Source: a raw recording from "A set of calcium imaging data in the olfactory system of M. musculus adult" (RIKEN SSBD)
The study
In vivo two-photon GCaMP imaging of the adult mouse olfactory system, from sensory neurons to mitral/tufted (M/T) cells, comparing activity during nasal airflow and during odors at several dilutions.

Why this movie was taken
It is one trial of a concentration series that includes 'Hex', butyric acid and blank trials, allowing comparison across odors and dilutions. The mouse is tracheotomized, with artificial sniffing (one cycle per 0.6 s, inferred). M/T cells of the olfactory bulb express GCaMP3, brighter when calcium rises; the structures are inferred to be dendrites in glomeruli. The odor is 'Hex' (hexanoic acid or hexanal) 1:100, inferred from the file label. Stimulus times are not recorded; onset at about 55 s is inferred from sampled trials of the series, and the end is unknown. Both panels show the same 509 x 24 µm strip (0.66 µm per pixel). Top: fluorescence. Bottom: dF/F against the mean of 48-53 s (black no change, red +30%, yellow +80%, white +150% or more, blue -25%, cyan -50%), blurred by 4 µm. There are 207 frames, 0.106 s apart, each the mean of 3 scans, covering 48.0-69.8 s of a 73 s recording. Motion and bleaching are not corrected.

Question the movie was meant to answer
Does M/T calcium signal change during this odor trial, and if so where along the strip, when, in which direction and for how long?

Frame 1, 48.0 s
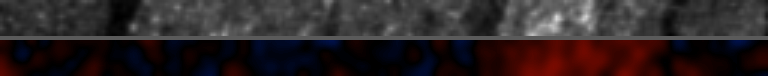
Mitral and tufted (M/T) cells, the output neurons of the olfactory bulb, each send a primary dendrite into one glomerulus, where axons of sensory neurons sharing an odorant receptor release glutamate onto the dendritic tuft. Periglomerular and other local interneurons shape that drive with inhibition, so an odor can excite some glomeruli and suppress others. GCaMP3 reports the resulting calcium, which follows spiking and synaptic input with a lag of a fraction of a second. Here artificial sniffs pull air through the nose about every 0.6 s; in other work, airflow alone drives sensory neurons, at least partly through their mechanosensitivity (PMC7378796, PMC8007577). The trial asks what the Hex odor adds to that background.

Odor is not expected until about 55 s, yet the M/T dendrites are not uniformly quiet. The brightest neuropil, about 60 µm wide, and the dimmer neuropil beside it both sit roughly 10% above their own 48-53 s mean. Together they span about 110 µm between dark gaps that are probably vessels or inter-glomerular borders, so they may be two glomeruli or parts of one. Elsewhere the deviations are weak, patchy and mixed in sign, consistent with noise. The raised pair may be following a sniff or spontaneous input, or decaying from earlier activity; one frame cannot separate these. The high resting brightness could reflect tonic calcium or simply more indicator.

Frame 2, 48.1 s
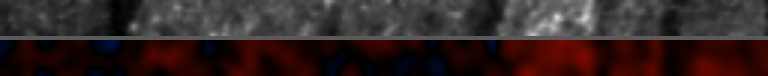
The M/T dendrites in the brightest neuropil stay about 10% above their pre-odor mean, so their raised calcium lasts at least two frames and is unlikely to be single-frame noise. The dimmer neuropil beside them, out to the next dark gap, has slipped slightly, from about 9% to 7%, and is patchier.

Elsewhere, calcium is now coming up. The large stretch across the gap moves from near baseline to about 5% above it in its farther half, and the neuropil beyond the dimmer neighbor's far gap reaches about 7%. A sniff could lift several glomeruli in quick succession, since 0.1 s is only about a sixth of a cycle, and the staggered rise suits glomeruli reached by, or responding to, airflow at slightly different times. Noise or slight tissue movement could do the same. It counts as sniff-driven only if it recurs about every 0.6 s. Odor is not expected yet.

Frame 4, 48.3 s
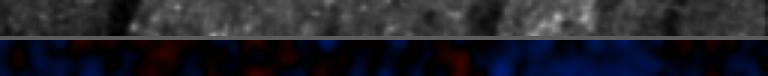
The M/T dendrites of the brightest neuropil lose their raised signal within about 0.2 s, falling from roughly 10% above their pre-odor mean to about 4%, then to about 5% below. The dimmer neighbor, up to the next dark gap, drops with them by nearly the same amount, so the two share an input or a disturbance. This dip is relative to a mean that includes any sniff peaks, so it could be the trough of an airflow cycle and need not be inhibition.

The fall is quick but not too quick for the indicator: stopped-flow work implies that GCaMP3 can lose half its calcium signal in roughly 0.1 s at body temperature (estimated from PMC4630588), although calcium clearance in dendrites could slow that. The dip is spread evenly through both pieces and does not gather at an edge, which argues against a sideways tissue shift. The large stretch across the gap peaked about 0.1 s later and is only now back near baseline. One swing cannot establish sniff coupling; a repeat near 48.7 s would support it, though pulsed movement could also repeat.

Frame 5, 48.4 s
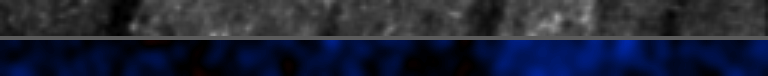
The M/T dendrites of the bright neuropil and its dimmer neighbor sink further together, to roughly 10% and 8% below their pre-odor mean. The rest of the strip, mixed in sign a frame ago, now drifts 1-5% below baseline too. Several glomeruli thus seem to approach a low at about the same time, with the deepest fall in the pair that had been raised at the start.

A shared lull between airflow-driven inputs would produce this, as sensory neurons release less glutamate and dendritic calcium is cleared. Synchronized inhibition is possible but cannot be distinguished here. The dip fills the neuropil evenly, and the fine dendritic structure stays in place, so sideways tissue movement is an unlikely cause. A small focus change could still dim everything together, although it would have to dim the bright pair at least twice as much as its neighbors. Recovery within the next 0.2-0.3 s would fit the sniff cycle.

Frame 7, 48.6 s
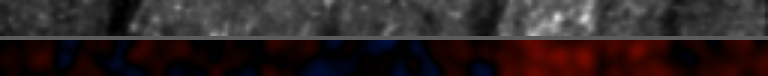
The M/T dendrites of the bright neuropil and its dimmer neighbor regain calcium signal quickly, going from about 10% below their pre-odor mean to near it in one frame and to roughly 9% above it in the next. This is the recovery expected of a sniff cycle: the earlier high at 48.0-48.1 s and this one lie about 0.5-0.6 s apart, close to the inferred airflow period. A fresh pulse of sensory-neuron glutamate, probably driven by airflow, would depolarize the tufts and let calcium back in.

The bright neuropil leads. At 48.5 s it is already rising while most of the large stretch across the dark gap is still slightly low, and that stretch now reaches only a weak, mixed signal. Such unequal, staggered change fits glomeruli differing in airflow sensitivity better than uniform dimming, and the fine dendritic texture stays in place. However, two highs are few, and breathing movement at a similar rate remains possible.

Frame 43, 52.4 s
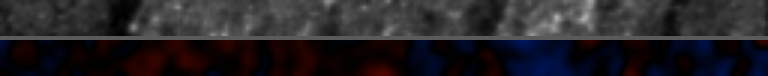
M/T dendrites are still cycling at rest with a steady 0.6 s period, about 2.6 s before the expected odor. The bright neuropil and its dimmer neighbor fall to roughly 10-12% below their mean at 52.0 s, peak about 7% above it at 52.2 s, and by 52.4 s the bright neuropil is falling again. Its low reading now is a position in the cycle and not sustained inhibition, although its cycle average has slipped by about 3% since the start, through bleaching or slow drift in activity.

The large stretch across the dark gap also cycles, by roughly 5% either way. Its farther half trails the bright neuropil by about 0.1 s and its nearer half by less, so the farther half is still raised when the bright neuropil first dips and still low as that recovers. Glomeruli may receive airflow-driven input later or more weakly, local inhibition may shift their timing, or they may hold different mixes of mitral and tufted dendrites, which lock to different sniff phases in other work (PMC7378796). This stagger argues against simple whole-field dimming, and fine structure shifts sideways by less than 0.2 µm, too little to explain swings of 20%. Odor must be judged against this rhythm.

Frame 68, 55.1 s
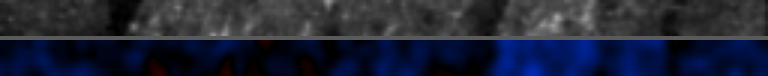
M/T dendrites are still following the 0.6 s rhythm as the expected odor onset arrives, and no odor response stands out yet. The bright neuropil rises from about 12% below its pre-odor mean at 54.4 s to about 5% above it at 54.7 s, then falls to 13% below by 55.0 s and is still 11% low at 55.1 s, with its dimmer neighbor following. That low comes one cycle after the previous one, so it is probably an airflow trough and not odor-evoked inhibition. Its recent peaks reach only 3-6% instead of the 9-13% seen at first, while the troughs have barely deepened, so the cycle average has sagged to about 4% below the mean before any odor.

The neuropil beyond the neighbor's far dark gap cycles too, staying raised through 54.8 s after the bright pair has fallen, which again suggests glomeruli with different input timing.

The large stretch passes through an ordinary trough of 2-5%, no different from its earlier ones. Odor transit and GCaMP3's lag would delay any response, so the next peaks are the test.

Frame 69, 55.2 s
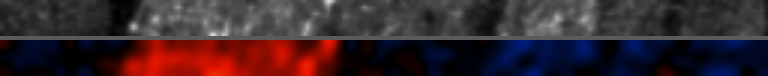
M/T dendrites in one part of the strip abruptly gain calcium, the first change here that looks like an odor response. The half of the large stretch farther from the bright neuropil, about 140 µm wide, goes from near its pre-odor mean to roughly 20% above it within 0.1 s. That far exceeds its resting swings of about 5%, and it comes at the expected onset. Probably odorant reaching the receptors has made their sensory axons release glutamate together, depolarizing these tufts.

The nearer half stays near baseline. The bright neuropil makes only a small airflow rise, from 13% below its mean to about 6% below. At rest the farther half trailed the bright pair; now it leads, which argues against an ordinary airflow peak or whole-field movement. The sharp functional edge runs along a thin oblique dim seam in the neuropil, so it probably marks a glomerular border. The responding unit is wide for one glomerulus, whose median diameter is about 78 µm in mouse (PMC12686850), so it could be a large glomerulus or two neighbors responding alike. Whether the rise lasts beyond one sniff is still open.

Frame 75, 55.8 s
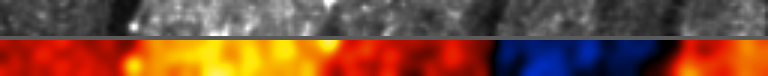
M/T dendrites now respond to the probable odor in both directions, and the response outlasts one sniff. The strongly driven glomerulus climbs to nearly 60% above its pre-odor mean by 55.4 s, sags to about 46% by 55.6 s, then reaches roughly 70% at 55.8 s. That second climb comes about 0.6 s after the first, so each sniff probably delivers another pulse of sensory glutamate before the calcium left by the last has cleared.

The second sniff also recruits more widely: the adjoining half of the stretch and the neuropil at both ends, raised only about 7-12% by the first sniff, reach about 25-40%, as if odorant were building up at the receptors.

The bright neuropil makes a stunted peak near 55.3 s, reaching only 6% below its mean, then sinks to about 14% below and barely rises with the second sniff. Its dimmer neighbor is lower by only a few percent. Airflow peaks that shrink as other glomeruli are excited suggest suppression, perhaps through local interneurons, though lost airflow drive would look similar. Opposite signs in steady structure argue against focus drift.

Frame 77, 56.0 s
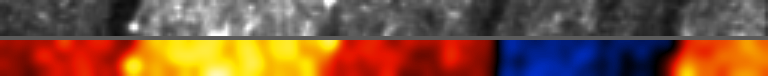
M/T dendrites in the strongly driven glomerulus near the crest of their second odor pulse: calcium climbs from roughly 70% above the pre-odor mean to just under 80% by 55.9-56.0 s, then levels off, with the brightest patches above 90%. This crest comes about 0.6 s after the first and is higher, as expected if each sniff's glutamate adds to calcium not yet cleared, though a rising odor concentration would do the same. The weaker glomeruli hold about 25%, and the neuropil at the end beyond the dimmer neighbor reaches about 50%, so the difference in strength persists, probably reflecting different receptor affinities.

The bright neuropil almost entirely misses the airflow peak due near 55.9 s. Its calcium stays about 14% low after a rise of only a few percent, and the dimmer neighbor stays about 6% low. One stunted and one nearly absent peak make cycle-to-cycle variation less likely and strengthen the case for odor-linked suppression, probably through local interneurons. Loss of sensory drive remains possible, because postsynaptic calcium alone cannot separate the two.

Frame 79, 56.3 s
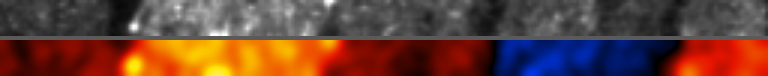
M/T dendrites in all the excited glomeruli lose calcium together after the second odor pulse, as expected between sniffs, when sensory glutamate release wanes and calcium is cleared. The strongly driven glomerulus falls from about 79% above its pre-odor mean to roughly 57%, keeping most of its gain. A small bright process at its edge, beside the dark gap, stays near 90%, so its elements do not decay equally. The adjoining half-stretch and the neuropil at the end beyond the strong glomerulus drop from about 25% to 13%, losing around half in 0.2 s, and the opposite end falls by about a third, from 49% to 32%. Probably a brief sniff-locked component makes up more of the weakest responses, while stronger or longer firing sustains the driven glomerulus.

The bright neuropil dips to about 16% below its mean at 56.2 s and recovers only to 13%, with its dimmer neighbor 8-10% low. This could be a remnant of the airflow trough on top of suppression; the peak due near 56.5 s will test it.

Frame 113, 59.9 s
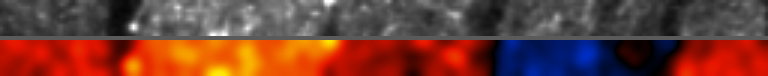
M/T dendrites are still in an odor-driven state nearly 5 s after onset, with excitation renewed at each sniff, but the strongest responses have begun to fade while weaker ones still build. The strongly driven glomerulus crested near 90% above its pre-odor mean from 56.6 to 57.8 s and now swings between about 50% and 77%. The neuropil at the end beyond the dimmer neighbor has also declined, from crests near 63% to about 50%. By contrast, the adjoining half-stretch and the other end rise to crests of about 40-50%, with less complete decay between sniffs at that end. Bleaching would dim them all, so sensory adaptation or growing inhibition probably trims the strongest drive, while the weaker glomeruli still accumulate calcium or recruit more firing.

The weaker glomeruli crest about 0.1 s before the strong one, although the strong one rose first at onset. Because it also lagged slightly at rest, this probably reflects its usual phase plus longer firing in each cycle.

The bright neuropil stays about 10-14% low with its 0.6 s airflow rhythm almost abolished, supporting sustained suppression or lost drive. Its dimmer neighbor has recovered nearly to baseline, also without a clear rhythm, so the pair no longer shares one level; they are probably separate glomeruli with different inhibitory or sensory input.

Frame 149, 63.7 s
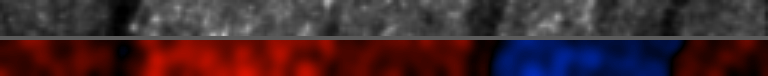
M/T dendrites lose most of their odor-driven excitation in a step near 61.5-62.3 s, and the airflow rhythm returns to the suppressed pair. The strongly driven glomerulus crests at 75% at 61.4 s, reaches only about 30% on the next sniff, and falls to 7% by 62.3 s; it then resumes smaller pulses between about 6% and 22-29%. The weaker glomeruli hold on one or two sniffs longer, and the end beyond the dimmer neighbor even rebounds to about 57% at 61.9 s before fading. By 63.7 s they crest near 10% or below. Odor delivery has probably ended. Yet simple washout would not obviously silence the most strongly driven glomerulus first, so sensory adaptation or inhibition following its own strong firing probably contributes, and its collapse may release the neighbor that rebounds.

The bright neuropil stays low on average, but from 61.8 s it pulses again with each sniff, between about 18-20% and 7-10% below its mean, roughly half its resting swing. Its dimmer neighbor touches baseline at 61.9 s, then slips to about 7-13% low, also pulsing. Airflow drive thus gets through again while the level remains depressed, which suggests lingering inhibition or incompletely recovered sensory drive. Bleaching may add a little, but cannot explain the stepwise loss.

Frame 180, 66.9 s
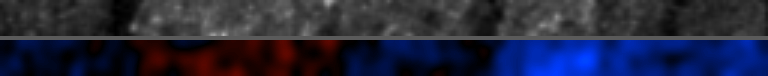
M/T dendrites keep losing odor-driven excitation, and only the strongly driven glomerulus still stands above its pre-odor mean. Its crests shrink from about 22% to 15% and its troughs from about 6% to baseline, so sniffs probably still carry residual odorant or drive it through airflow. A small process at its border with the adjoining half-stretch stays near 10% between pulses, again showing unequal decay. The weaker glomeruli now hover within a few percent of baseline, and the neuropil beyond the neighbor's far gap has crossed from excitation to about 5-12% below.

The bright neuropil sits lower still, about 18-20% below at troughs, yet it recovers to roughly 7-12% below once per cycle, cresting about 0.1 s before the strong glomerulus as airflow peaks did at rest. Sniff-locked input therefore still reaches it, but its swing remains about half the resting one. Persistent inhibition or adapted sensory drive would explain this. Its cycle average is not deepening over these 3 s, which argues against steady bleaching as the main cause, and a uniform focus loss would not spare the weaker glomeruli.

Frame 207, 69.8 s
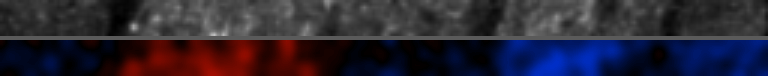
M/T dendrites of the strongly driven glomerulus no longer hold calcium between sniffs: they fall to their pre-odor mean or just below at each trough from 67.2 s on, then climb to roughly 11-16% within 0.2-0.3 s. That crest has hardly shrunk since 66.9 s, but the swing, about 14%, is still larger than the resting 10%. Sustained odor excitation has thus cleared, and airflow drive, probably with residual odorant or raised excitability, could account for what remains. The adjoining half-stretch and the end beyond the strong glomerulus stay near baseline, whereas the other end, excited by odor earlier, is now about 9% low with a weaker rhythm than at rest.

The bright neuropil is recovering only partly. It still dips about 18% at 69.4 s but crests 5-8% below its mean, about 0.1 s ahead of the strong glomerulus, the same lead as at rest. Its swing is a little over half the resting size, so inhibition or weakened sensory drive probably persists, with bleaching or focus drift possibly adding to the deficit. Over the trial, then, strong excitation lasted about 6-7 s and faded over the following seconds, while suppression began with it and outlasted it, unfinished when the movie ends.

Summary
Mitral/tufted (M/T) dendrites receive sensory-neuron glutamate in glomeruli and are shaped by local inhibition; GCaMP3 reports the resulting calcium. Before odor (48.0-55.1 s), glomeruli cycled every 0.6 s, as expected of airflow drive, by about 10% either way in the bright neuropil, which led, and about 5% elsewhere. At 55.2 s a strip of neuropil about 140 µm wide, probably one large glomerulus or two alike, jumped 20% above its mean, reached nearly 80% by 56.0 s and about 90% from 56.6 to 57.8 s. A second sniff recruited weaker glomeruli. Meanwhile the bright neuropil lost its airflow peaks and stayed 10-16% low, probably through inhibition or lost sensory drive. Excitation pulsed with each sniff; the strong glomerulus slowly faded while some weaker ones built until about 59 s. At 61.5-62.3 s the strong glomerulus collapsed first, one end rebounded briefly, and rhythm returned to the bright neuropil. Residual pulses then waned. By 69.8 s the strong glomerulus swung by about 14% around a mean near 6%, while the bright neuropil remained low.

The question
Yes. Calcium rises in most of the strip and falls in one part. The strong glomerulus rises from 55.2 s, and the adjoining half-stretch and both end regions mainly from about 55.8 s. Strong excitation lasts about 6-7 s, with weaker sniff-locked pulses afterward. The bright neuropil is low from about 55.4 s to the end; its dimmer neighbor follows less consistently. Frames at 48.0 and 48.6 s show resting peaks, 55.2 s the onset, 59.9 s opposite signs side by side, 62.3 s the collapse, and 69.8 s the incomplete recovery. In a blank trial of the same field, the bright neuropil keeps its rhythm and no region is strongly excited, although the strong glomerulus and the bright neuropil dip about 5% from roughly 55 to 61.5 s and the strong one rebounds. The large changes therefore depend on odor, while a small part may come from switching the air stream. Butyric acid excites the other regions but hardly the strong glomerulus, so the pattern is odor-specific, and its edge falls at the same seam. Stimulus times are still inferred, cause is not resolved, and the bright neuropil had already sagged about 4% before odor. The late suppression is deeper than in the blank (about 13% against 5%), so bleaching or focus drift can explain only part of it.

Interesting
First, the suppressed neuropil is the one with the largest resting airflow rhythm. Odor may quench airflow-driven output through lateral inhibition, sharpening contrast. In the 1:8100 trial, excitation is weaker but the suppression is deeper, about 24%, so it does not simply scale with odor strength. I am fairly sure of the suppression, unsure of its mechanism. Imaging sensory axons in the same glomeruli, or blocking GABA receptors locally, would separate inhibition from lost input.

Second, the strong glomerulus rises first at onset yet crests about 0.1 s after the weaker ones from the second pulse on, and it collapses before them at the end. It lags slightly at rest too, so the crest lag may be its own phase plus prolonged firing. The early collapse, seen also at 1:300, suggests adaptation or inhibition built up by strong firing. Confidence is moderate, because the lag is about one frame. Faster scanning or electrical recording across dilutions would test it.

Third, the kymograph's spot hardly responds to the first sniff, then builds over several sniffs to a maximum near 58.9 s, above 80% at its center, against about 40% in its surroundings. The surroundings and the end beyond the strong glomerulus build over the same sniffs, so the slow growth is shared and only its size is local. It could be a small separate glomerulus or one strongly driven tuft. Sparse labelling of single M/T cells and measuring odor concentration at the nose would distinguish these from slow odor arrival.

